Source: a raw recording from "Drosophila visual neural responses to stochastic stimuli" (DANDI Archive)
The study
The authors alter ion channel expression in single cell types of the Drosophila motion-detection circuit and ask how the timing of their signals relates to the speed tuning of motion detection. Mi1 neurons are excitatory medulla inputs to the direction-selective T4 cells, which respond to moving light edges.

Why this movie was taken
It is one of many recordings of Mi1 activity during visual stimulation, made in control flies and in flies with more or less of the potassium channel slowpoke in Mi1. This one is a control female with no manipulation listed. The optic lobe of the living fly was imaged by two-photon microscopy (930 nm excitation). Mi1 neurons express GCaMP6f (grey, brighter when calcium rises). There is one panel. The clip is an excerpt (raw frames 3983-4762 of 11576), with 4 raw frames averaged per movie frame, about 0.31 s apart, for 59.69 s; timing assumes the stated 13 Hz rate (the series header says 3 Hz, taken to be an error). What was shown during the clip, and when, is not stored. Contrast is fixed, with slight smoothing. Frames appear already motion-corrected, so jumps or black margins may occur; stripes or uniform flicker are probably stray stimulus light. Scale not recorded. The clip was not chosen for its content.

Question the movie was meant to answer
Does calcium in Mi1 neurons of a control fly change during a session with visual stimuli, and if so where and with what time course?

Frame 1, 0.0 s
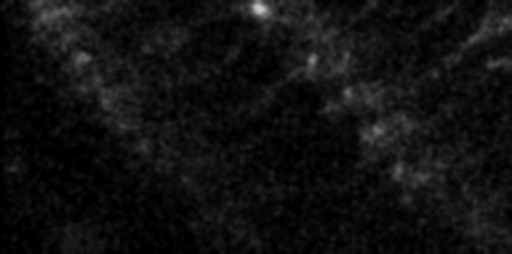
Mi1 neurons repeat once per visual column through the medulla, so neighbouring cells sample neighbouring points in space. From other work, each Mi1 has arbors in layers M1 and M5 of the outer medulla, where it receives lamina input, notably from L1, and in M9/10, where it excites T4 dendrites. L1 is inhibited by light and releases glutamate, which inhibits Mi1, so brightening relieves Mi1 of inhibition and depolarizes it; GABA receptors also shape this response (PMC6845231), so L1 is not the only control. Calcium then enters, driving transmitter release and GCaMP6f fluorescence. Slowpoke, a calcium-activated potassium channel, could shape how quickly that depolarization ends, and the wider study asks whether such timing sets T4 speed tuning; this control fly supplies the unmanipulated reference.

Here the Mi1 processes form two roughly parallel rows of patchy arbors, with a faint neurite running from one row toward the other and thin fibres extending away on the far side. This fits two synaptic layers joined by columnar axons, probably an outer-medulla layer and M9/10, though the frame does not settle which is which. Most arbors are dim, suggesting low calcium or weak expression, while one compact varicosity is much brighter. It could hold more calcium or simply more indicator, and a single frame cannot separate these or show whether a stimulus is on.

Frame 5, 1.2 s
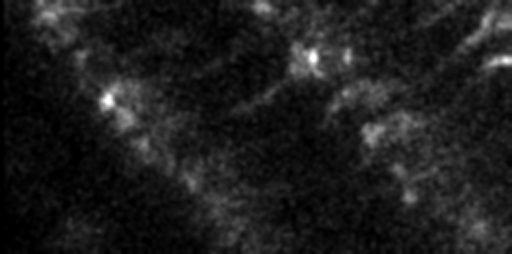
Calcium rises in many Mi1 neurons at once, and in both synaptic layers. After a quiet, slightly dimmer moment, arbors in both rows brighten together by 0.6 s, and several keep climbing through 1.2 s; the connecting neurite and far-side fibres brighten too. The gaps between arbors stay dark, arguing against stray light. The likeliest cause is a brightening that silences L1 and so relieves Mi1 of glutamatergic inhibition across several columns. Depolarization spreading along each axon would then open calcium channels in both layers, and the continued climb suggests lasting drive, with indicator kinetics slowing the apparent rise.

The initially brightest varicosity fades meanwhile, so its brightness was not just fixed indicator content. Its column may see the opposite contrast change, or a small focus shift may contribute to both changes. Mi1 ends in M9/10 and its cell bodies lie outside the medulla, so the row with far-side fibres is probably the outer layer and the other M9/10.

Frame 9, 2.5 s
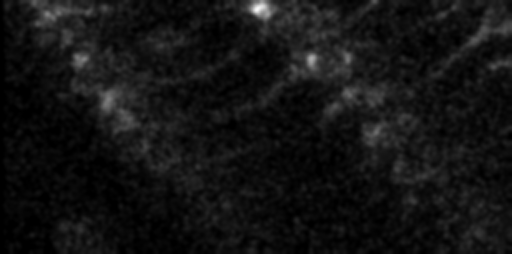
Calcium now falls through most of the Mi1 population, in both layers, ending the shared rise. The decline is staggered: arbors toward one end of both rows are already fading by 1.5-1.8 s, while the brightest inner-row terminal stays high until 2.2 s and then drops sharply by 2.5 s. Renewed L1 glutamate release after a darkening would inhibit Mi1, close its calcium channels and let pumps clear the calcium; adaptation to steady light could do the same. Slowpoke may help repolarize the cells, but this movie cannot test that. The stagger may mean columns lose their drive at different times, as with a spatially patterned stimulus, though brighter sites also simply stay visible longer.

One compact varicosity in the probable outer row brightens as its neighbours fade, most by 2.5 s, so its column may receive opposite contrast. A small focus shift could contribute, since thin neurites between the layers come into view as others weaken.

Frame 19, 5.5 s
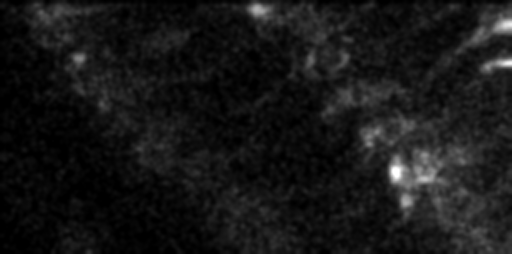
Mi1 activity changes from a weak shared rise to a strong, local one. Between 3.1 and 4.0 s calcium recovers modestly in both layers, with one terminal in the probable M9/10 row highest at 4.0 s, then falls through most of that row by 4.9 s. Meanwhile a small group of neighbouring outer-row arbors holds its calcium, climbs slowly from 4.6 s and jumps by 5.5 s, while arbors farther along the row stay dim. Brightening confined to one or a few columns would do this: Mi1 there is released from L1 inhibition while its neighbours are not. Such column-by-column signalling is what T4 needs to compare neighbouring points in space.

Two far-side fibres also brighten, from about 3.1 s onward. They may be Mi1 neurites carrying depolarization, but their earlier start means they need not belong to the same cells, and focus drift could contribute. The matching inner terminals show at most a faint haze, perhaps because they lie out of plane.

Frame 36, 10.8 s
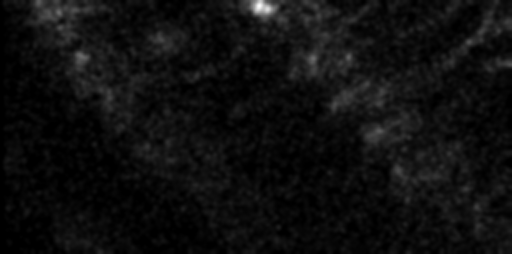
The local Mi1 response flares repeatedly for about five seconds before it shuts off. The outer-row group that jumped at 5.5 s dips at 5.8 s, is high again at 6.5 s, when its neighbour also brightens and the M9/10 row rises weakly, then sinks to about half its peak by 8.3-8.9 s. GCaMP6f usually decays in well under a second or so, so this lingering level probably reflects continuing calcium entry. At 9.2 s the group surges back almost to its earlier peak within one frame, its neighbour rises higher than before, and much of M9/10 brightens weakly. Renewed brightening that lifts L1 inhibition would do this. The group falls sharply by 9.8 s and is nearly dark by 10.8 s, while the neighbour fades later, which suggests column-specific drive rather than a uniform loss of signal.

The far-side fibres peak with the arbors at 6.5 s, sink with them, saturate the display at 9.2-9.5 s and are dim by 10.2 s. This is what Mi1 neurites sharing the same drive would do, whether or not they belong to the same cells. The isolated varicosity brightens as the others fade, consistent with opposite contrast or with a small focus shift.

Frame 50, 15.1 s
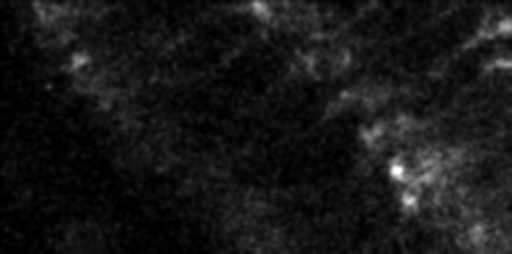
A few neighbouring Mi1 columns switch back on after about four seconds of low activity. Both layers show only small fluctuations from 10.8 to 13.5 s. Two compact varicosities in the outer row then begin to glow at 14.5 s and surge by 15.1 s, along with the diffuse arbor beside them and, more weakly, arbors farther along the row. Local brightening that releases these Mi1 cells from L1 inhibition would explain this fast calcium entry. The rest of the outer row changes little and most of the M9/10 row stays dim, so neither a uniform light flash nor a whole-field focus change fits well. The matching terminals probably lie out of plane, since M9/10 shows only a doubtful haze.

The far-side fibres recover a little at 11.4 s, dim by 12.3 s and return, while the isolated varicosity tends to do the reverse. Focus may explain these small opposed changes, weakening the opposite-contrast reading. The fibres brighten modestly with the arbors by 15.1 s, one of them already flickering at 14.2 s, but shared activity remains unproven.

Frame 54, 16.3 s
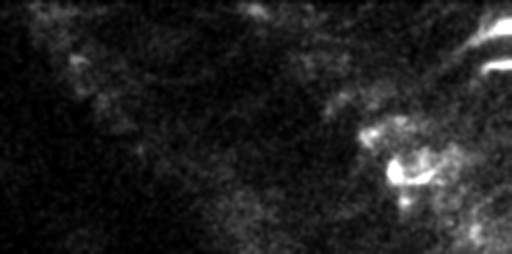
One Mi1 arbor in the outer row becomes strongly active, and calcium now fills its connected branches rather than just one varicosity. After pausing at 15.4 s, the varicosity climbs from 15.7 s and reaches display saturation. The thin process joining it to the arbor brightens alongside it, and side branches stand out by 16.0-16.3 s. This continuity suggests depolarization spreading through a single cell, opening calcium channels along its branches, probably because lasting local brightening keeps it free of L1 inhibition.

The varicosity beside it takes a different course, weakening until 15.7 s and then rising past its 15.1 s level by 16.3 s. It may belong to another column whose drive dipped briefly, though focus could contribute. The next arbor along the row rises clearly only by 16.0-16.3 s, as if its drive arrives later or more weakly. M9/10 gains only faint haze.

The upper far-side fibre rises steadily and the lower one jumps at 16.3 s alongside the arbors. This strengthens the case for shared Mi1 activity, but the simultaneous fading of the isolated varicosity keeps a focus contribution possible.

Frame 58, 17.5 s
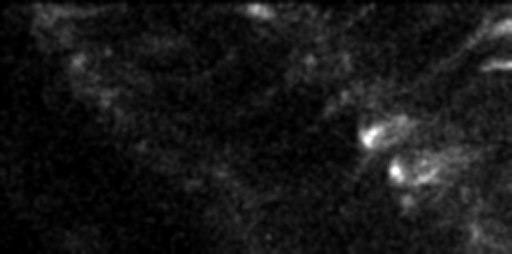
Calcium drive shifts between neighbouring Mi1 arbors: the strongly active one winds down while the next along the outer row gains. In the first, the connecting process and side branches drop sharply by 16.6 s, then the whole arbor declines more slowly, with its main varicosity still the brightest part at 17.5 s. The large varicosity may clear calcium more slowly than thin branches, or keep some entry going as L1 inhibition returns. The small varicosity beside it fades too.

The neighbouring arbor dips at 16.6 s, then climbs to 17.5 s, supporting a later drive to its column. Opposite trends in adjacent cells fit a patterned stimulus better than uniform light, but two arbors cannot reveal motion, and a small focus change may explain the shared dip.

The far-side fibres stay bright at 16.6 s and then fade, lagging the first arbor, so a shared source remains possible but unproven. M9/10 loses its faint haze.

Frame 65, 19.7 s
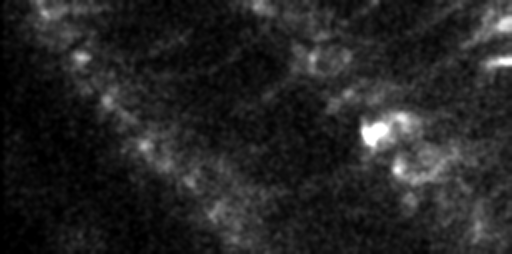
Mi1 neurons return to a broad rise in both layers, with one strong local response on top of it. The outer-row arbor that was gaining at 17.5 s holds its calcium until 18.2 s, slips by 19.1 s, then surges by half at 19.4 s and stays saturated at 19.7 s as its branches brighten. The M9/10 row, nearly silent until 19.1 s, rises along most of its length over the same two frames. Brightening across many columns, strongest in this one, would relieve these cells of L1 inhibition together.

The previously dominant arbor does not simply decline: its varicosity flickers at a high level through 19.4 s, so drive to its column persists for about five seconds in all. It dims only at 19.7 s, while its neighbour stays saturated. Its column may then be losing drive or adapting, which again fits patterned input.

A faint neurite runs from near the surging arbor toward M9/10 at 18.2 s, consistent with a columnar axon. By 19.7 s the isolated varicosity dims and a ring-like arbor appears, so focus may exaggerate the last step, but the rise had already begun.

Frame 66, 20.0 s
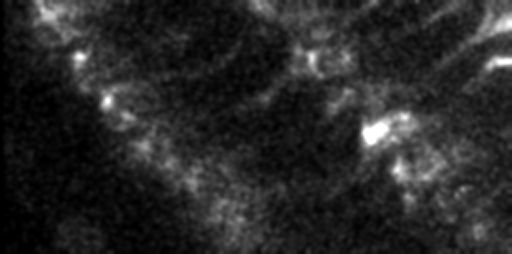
The shared Mi1 rise continues and strengthens in columns that had lagged, in both layers. Two neighbouring M9/10 terminals brighten sharply within one frame, and fine processes around them and at that end of the row become visible. An outer-row arbor opposite them, linked toward M9/10 by a thin neurite, gains about 40% in the same frame. Continued relief from L1 inhibition would sustain depolarization along these axons and open calcium channels at the terminals that excite T4.

The rise is uneven: the next terminal along the row loses its compact peak and becomes diffuse, while haze grows farther along. Columns may differ in drive, but these changes in shape, with sharper thin neurites between the layers and on the far side, suggest that a slight focus change also contributes.

The dominant outer-row arbor stays saturated, so its calcium could still be rising or have levelled off. Its neighbour loses some brightness along its rim as its interior fills in, again probably partly focus. With both ends of these columns rising together, one frame shows no delay between layers.

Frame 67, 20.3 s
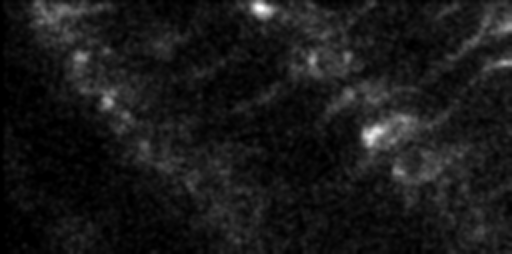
The broad Mi1 rise ends abruptly: within one frame calcium signal falls in both layers, with the inner terminals losing most of their gain and the dominant outer-row arbor dropping out of saturation while its varicosity stays brightest. The arbor that had been active since about 15 s also loses half its signal, so its five-second response ends here too. A darkening that restores L1's glutamate release could repolarize many Mi1 cells together, closing calcium channels while pumps and buffers clear calcium. GCaMP6f can decay nearly this fast, but focus probably steepens the fall: the isolated varicosity flares as nearly everything else dims, and the neighbouring arbor changes from a filled patch to a hollower ring. Opposite contrast in that varicosity's column remains possible, but its repeated link to shape changes makes it less convincing.

A faint process now runs from the dominant arbor toward a far-side fibre, which also dims. It looks like a Mi1 neurite heading farther outward. If this row is M5, the fibre could be the axon running on to the M1 arbor as easily as a fibre to the cell body; crossing neurites could look the same.

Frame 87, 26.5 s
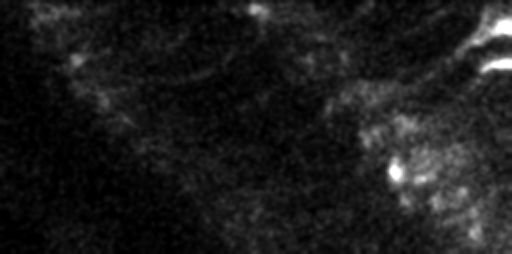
Mi1 activity passes through a quiet spell and a weak shared rise before a strong local response begins. Calcium keeps falling in both layers to 21.2 s and stays low to 22.5 s. At 23.4 s it recovers modestly across both, most clearly in the M9/10 terminals, then fades in most of them by 25.5 s, as a brief, weak brightening over many columns would produce. One M9/10 terminal stays raised to about 25.8 s, so its column keeps some drive.

The arbor beside the one that dominated at 19.7 s then becomes strongly active. Its varicosity, only faintly raised at 25.5 s, more than doubles by 25.8 s and is saturated at 26.5 s, when its branches and arbors farther along the row are bright too. Release from L1 inhibition in these columns would explain this, while the dim M9/10 row argues against a field-wide flash; matching terminals may lie out of plane.

The far-side fibres follow both rises and saturate with the second, one of them flickering up at 25.2 s before the varicosity. Together with faint processes joining them to the outer row, this strengthens the case that they are Mi1 neurites, though focus may add to the last jump.

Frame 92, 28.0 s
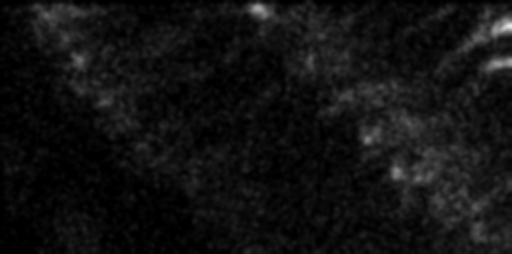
The strong local Mi1 response ends quickly, with most of the calcium lost within about 0.6 s. At 26.8 s arbors along the active stretch of the outer row are already fading, while the main varicosity stays bright and joins its arbor through a continuous process, again fitting one cell. Both drop sharply by 27.1 s and then decline slowly and unevenly, the varicosity remaining the most distinct site at 28.0 s. This fall is about as fast as GCaMP6f usually allows, so calcium entry probably shut off abruptly as L1 inhibition returned. That contrasts with the drawn-out decay after 6.5 s, where drive seemed to persist.

The far-side fibres leave saturation over the same frames, then level off, supporting their identity as Mi1 neurites. The isolated varicosity does not flare this time, so focus is a weaker explanation for the fall. M9/10 terminals change little, consistent with a response confined to certain columns whose inner endings lie out of plane.

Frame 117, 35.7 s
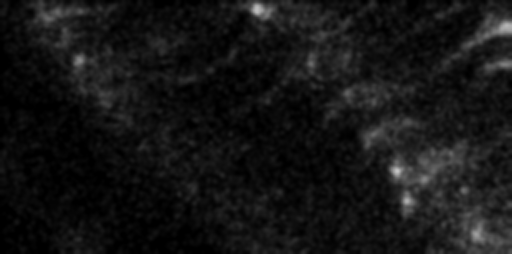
Mi1 neurons give another local outer-row response, then one sustained in a single M9/10 terminal, then a local one again. At 28.6-28.9 s the main varicosity, its arbor and a spot farther along the row rebound from 28.0 s, so drive to this stretch had paused rather than ended, and by 29.2 s activity passes to the next arbor. Renewed release from L1 inhibition in these columns would do this. By 29.8-30.5 s the outer arbors have lost most of this gain.

One M9/10 terminal follows a different course: it brightens from 28.9 s, peaks at 30.2 s and fluctuates at a high level to about 33 s, with a connecting neurite visible and only weak rises along the rest of its row. No outer arbor matches this; its own may lie out of plane, though a sharper isolated varicosity hints at a focus contribution near 31-32 s. Both layers are dimmer by 34.5 s.

At 35.7 s two compact outer-row varicosities and the arbor beside them brighten while M9/10 stays dim, resembling the 15.1 s response and suggesting renewed drive to a few columns. The far-side fibres follow the outer arbors through both rises, but not the inner terminal, further supporting their identity as neurites of outer-row Mi1 cells.

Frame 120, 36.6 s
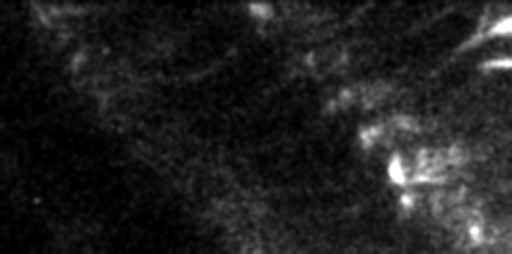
The local Mi1 response builds over about a second and spreads through one outer-row arbor and its neighbours. The main varicosity climbs in every frame and saturates by 36.0-36.3 s. The process joining it to the arbor strengthens from 36.0 s, and the finer branches gain most in the last step. Sustained relief from L1 inhibition would keep calcium channels open here, with branches that admit less calcium becoming visible later, so their lag need not be a conduction delay. The repeat of the 16.3 s pattern suggests that this cell is reliably recruited.

The second varicosity also climbs in every frame, nearly doubling by 36.6 s, so here it shares the drive closely; it could be a branch of the same cell or a neighbour driven in parallel. Arbors on either side also gain, suggesting that drive reaches several columns.

The far-side fibres intensify by 36.3 s and saturate at 36.6 s, again following the outer row. M9/10 shows only diffuse haze while one terminal loses its compact peak. The isolated varicosity also softens, so a small focus shift may sharpen the last step, but not explain the earlier steady climb.

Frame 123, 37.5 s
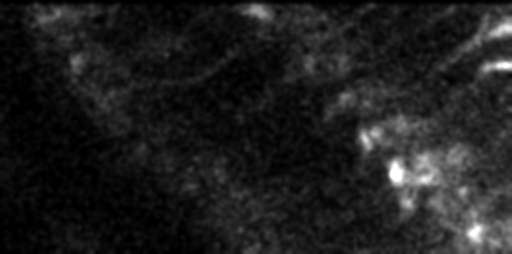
The local Mi1 response persists through a brief dip. Calcium signal falls across the outer row at 36.9 s, then rebuilds over the next two frames until the main varicosity saturates again and its arbor regains much of its brightness. A short darkening could restore L1 inhibition and then release Mi1 again. However, the isolated varicosity stays compact as most other structures dim, and the arbor changes from a linear branch to a looped patch, so focus probably deepens the dip. Either way, the recovery suggests that drive to this cell has not ended.

The second varicosity dips with the main one and recovers partly at 37.2 s, but slips again at 37.5 s as the main one keeps rising, while a bright spot farther along the row regains full strength. Separate drive could explain this late mismatch, although the varicosity also changes shape. The far-side fibres dip and partly recover with the main arbor, again as Mi1 neurites would. M9/10 loses its haze and gains little back, so no matching terminal response is resolved.

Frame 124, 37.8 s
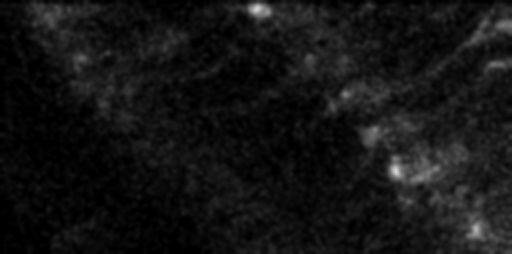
Calcium probably falls again in the active outer-row Mi1 cells, but a focus change makes the size of the drop uncertain. Within one frame the main varicosity leaves saturation, its arbor and neighbours lose much of their signal, and the far-side fibres dim steeply. Returning L1 inhibition could close calcium channels while pumps and buffers clear calcium, and GCaMP6f can follow much of such a fall.

However, the isolated varicosity brightens as the rest fades, the looped arbor becomes a linear branch again, and a thin neurite from the outer row toward a far-side fibre sharpens. The same combination accompanied the drop at 20.3 s, so the tissue may be returning to a similar plane. That neurite again supports the fibres being Mi1 processes.

The main varicosity stays the brightest site in its arbor, so some drive may persist, and the dip at 36.9 s recovered. M9/10 changes little, giving no sign of a matching terminal response.

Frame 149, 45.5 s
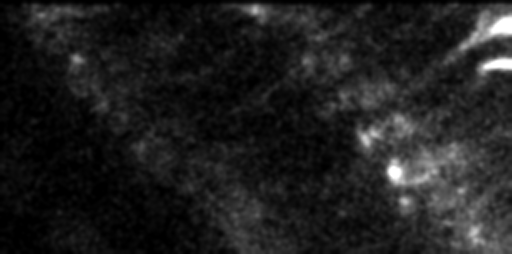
The local Mi1 response outlasts the drop at 37.8 s, shuts off, and starts again after about four seconds of low calcium. By 38.5-39.1 s the main varicosity and its branch have largely recovered, so drive persisted and this response lasts nearly five seconds in all. Both are nearly dark by 40.3 s, as returning L1 inhibition would cause. At 41.5 s calcium rises for about one frame in both layers, most clearly at one end of the M9/10 row, while the main varicosity hardly changes; a brief brightening over many columns would do this.

Between 44.3 and 45.5 s the same varicosity surges to saturation, with its branch, the small varicosity beside it and neighbouring arbors. Local responses beginning around 5, 15, 25.5, 35 and now 44.5 s suggest a stimulus that recurs roughly every ten seconds and is on for about half of each cycle, though its timing is not stored.

The far-side fibres fade with these arbors and saturate slightly before the varicosity peaks, as Mi1 neurites would. Diffuse haze appears at the nearer end of M9/10, perhaps matching terminals just out of plane. The isolated varicosity dims at the surge, so focus may contribute, but cannot easily explain its size.

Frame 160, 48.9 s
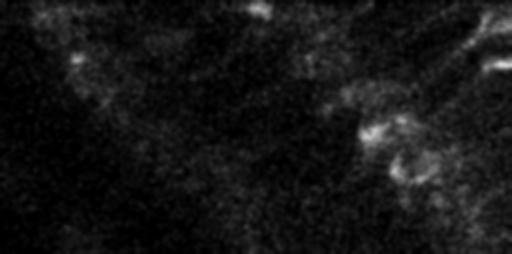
The local Mi1 response lasts about three more seconds, and activity shifts toward the next arbor along the outer row before both fall. The main varicosity and its neighbour dip together at 46.2-46.5 s, when focus may contribute, then recover by 47.1 s. The main one stays high to 48.6 s while its branches fill in; the neighbour climbs from 46.8 s to a peak near 47.7 s. By 48.9 s the main varicosity has lost more than half its signal and the neighbour is the brighter of the two. Light drive reaching, or leaving, the neighbour's column later would do this as L1 inhibition lifts and returns at different times. A similar order followed 16.3 s, so a recurring pattern is plausible, though two arbors cannot show motion.

The small varicosity fades ahead of the main one, which may reflect separate drive. A process runs from the neighbouring arbor toward the lower far-side fibre at 47.4 s, and both fibres dim at 48.9 s with the arbors, as Mi1 neurites would. The M9/10 haze weakens without any terminal resolving.

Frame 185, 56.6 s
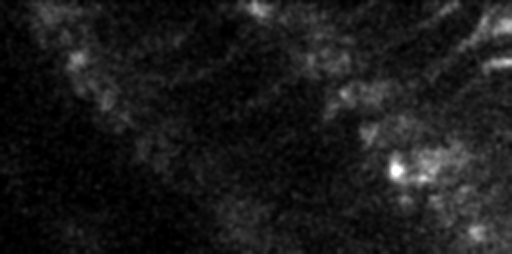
The local Mi1 response revives once more, shuts off for about four seconds, then switches on again much as the roughly ten-second recurrence would predict. At 49.2-49.5 s the main varicosity and its neighbour rebound, the neighbour to near its earlier peak, with a brief rise in one M9/10 terminal. Both arbors drop sharply at 49.8 s, the neighbour lagging, and are nearly dark from 51.4 to 52.9 s, as returning L1 inhibition would cause.

Between 54.5 and 55.4 s the main varicosity surges to saturation, with its branches, the small varicosity and arbors farther along the row. Its calcium then falls to about half at 56.0 s and is high again at 56.3-56.6 s, too fast a swing for steady drive, though focus may add to it. The small varicosity recovers less, which may reflect separate drive, and the neighbour gains only a little.

The far-side fibres and a spot farther along the row brighten at 53.8-54.2 s, before the main varicosity, during a faint rise shared by several arbors. Some fibres may therefore serve other Mi1 cells recruited earlier. Haze reappears at the nearer end of M9/10 at 55.4 s, as at 45.5 s, fitting out-of-plane terminals. The isolated varicosity changes little through these swings, so focus alone is a poor explanation.

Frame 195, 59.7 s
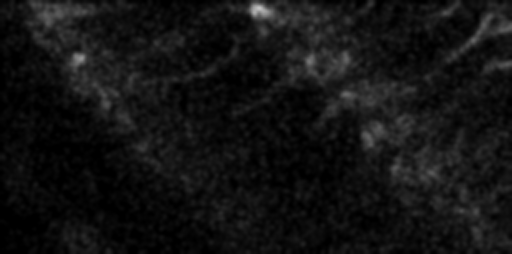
The local Mi1 response ends in swings and is almost gone by 59.7 s. The main varicosity stays bright to 57.2 s, drops to well under half by 57.8 s, then surges back at 58.5 s almost to its earlier level, with its branches, the neighbouring arbor, a spot farther along the row and the far-side fibres. It weakens, is still raised at 59.1 s, and falls steeply by 59.7 s. Drive that wanes and returns would do this, as L1 inhibition comes and goes. Neurites between the layers sharpen at the end, so focus may exaggerate the last drop. The fibres follow each swing, as Mi1 neurites would.

The neighbouring arbor rises only modestly at 58.5 s and never overtakes the main one, so the sequential shift seen after 16.3 and 45.5 s is less reliable than I suggested. M9/10 changes little apart from its haze.

Overall, Mi1 calcium does change in this control fly: brief rises shared by both layers, and strong responses in particular outer-row arbors that flicker for about four to five seconds and stay low for about as long. Their roughly ten-second recurrence suggests a repeated stimulus, but without its timing neither visual drive nor any role of slowpoke is established.

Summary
Mi1 neurons repeat across visual columns. From other work, L1 inhibits them with glutamate and GABA also shapes their ON response (PMC6845231); brightening silences L1, so Mi1 depolarizes, calcium enters and T4 is excited in M9/10. Here GCaMP6f reported two kinds of activity. Brief rises shared by the probable outer-medulla row, perhaps M5, and M9/10 appeared around 0.6-2.2, 19.4-20, 23.4 and 41.5 s, and one M9/10 terminal stayed active at 29-33 s. Stronger responses were confined to a stretch of outer-row arbors around one varicosity, in six epochs: about 5-9.5, 15-20, 25-29, 35-40, 44.5-50 and 55-59 s. Its neighbour joined late in several, most at 16-20.3 and 47-49.5 s. Each epoch rose in one to two seconds, flickered for about four to five, and fell in about a second or less, so calcium entry probably waxed and waned and then stopped. Between epochs these arbors stayed low for about as long. Far-side fibres followed the outer arbors, as Mi1 neurites would. Focus shifts probably exaggerated some steps, notably at 20.3 and 37.8 s.

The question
Largely answered for where and when, not for why. Mi1 calcium clearly changes: the main outer-row varicosity and its arbor are dim at 0.0 s, bright at 15.1 s, saturated at 37.5 s and dim again at 59.7 s. The strongest changes are in a few outer-row arbors and far-side fibres, in epochs of about four to five seconds recurring every ten; M9/10 changes less, most clearly at 1.2, 20.0 and 30.2 s. Smooth multi-frame rises and unequal behaviour of neighbours argue against focus or stray light as the whole cause. Saturation hides peak sizes, and 0.31 s sampling with GCaMP6f kinetics blurs onset and decay. Without stimulus timing, visual drive is unproven, and one control fly cannot show what slowpoke does.

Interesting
First, the same outer-row stretch was active once every ten seconds throughout the clip, for about half of each cycle. Another control and two slowpoke-overexpressing flies show the same period, so a shared stimulus schedule is likelier than an internal rhythm, although a further control does not show it clearly. Recurrence is certain, its cause only probable; align traces to the stimulus log and compare with recordings in darkness.

Second, the strongest outer-row responses lacked resolved M9/10 partners, with only haze, for example at 45.5 and 55.4 s. Another outer arbor, linked toward M9/10 by a thin neurite, did rise and fall with one inner terminal (correlation about 0.9), so the two ends of a column can be active together. Out-of-plane terminals are therefore likelier than a real difference between compartments. Confidence is moderate; sparse labelling and fast volumetric imaging would follow both ends of one cell.

Third, the small varicosity beside the main one usually rose with it but often faded earlier, and some far-side fibres brightened before the main varicosity, as at 53.8-54.2 s. Neighbouring columns may be driven at different times, or parts of one cell may handle calcium differently. The mismatches are modest, their meaning uncertain; trace single cells, map their receptive fields, and image a red structural marker to correct for focus.

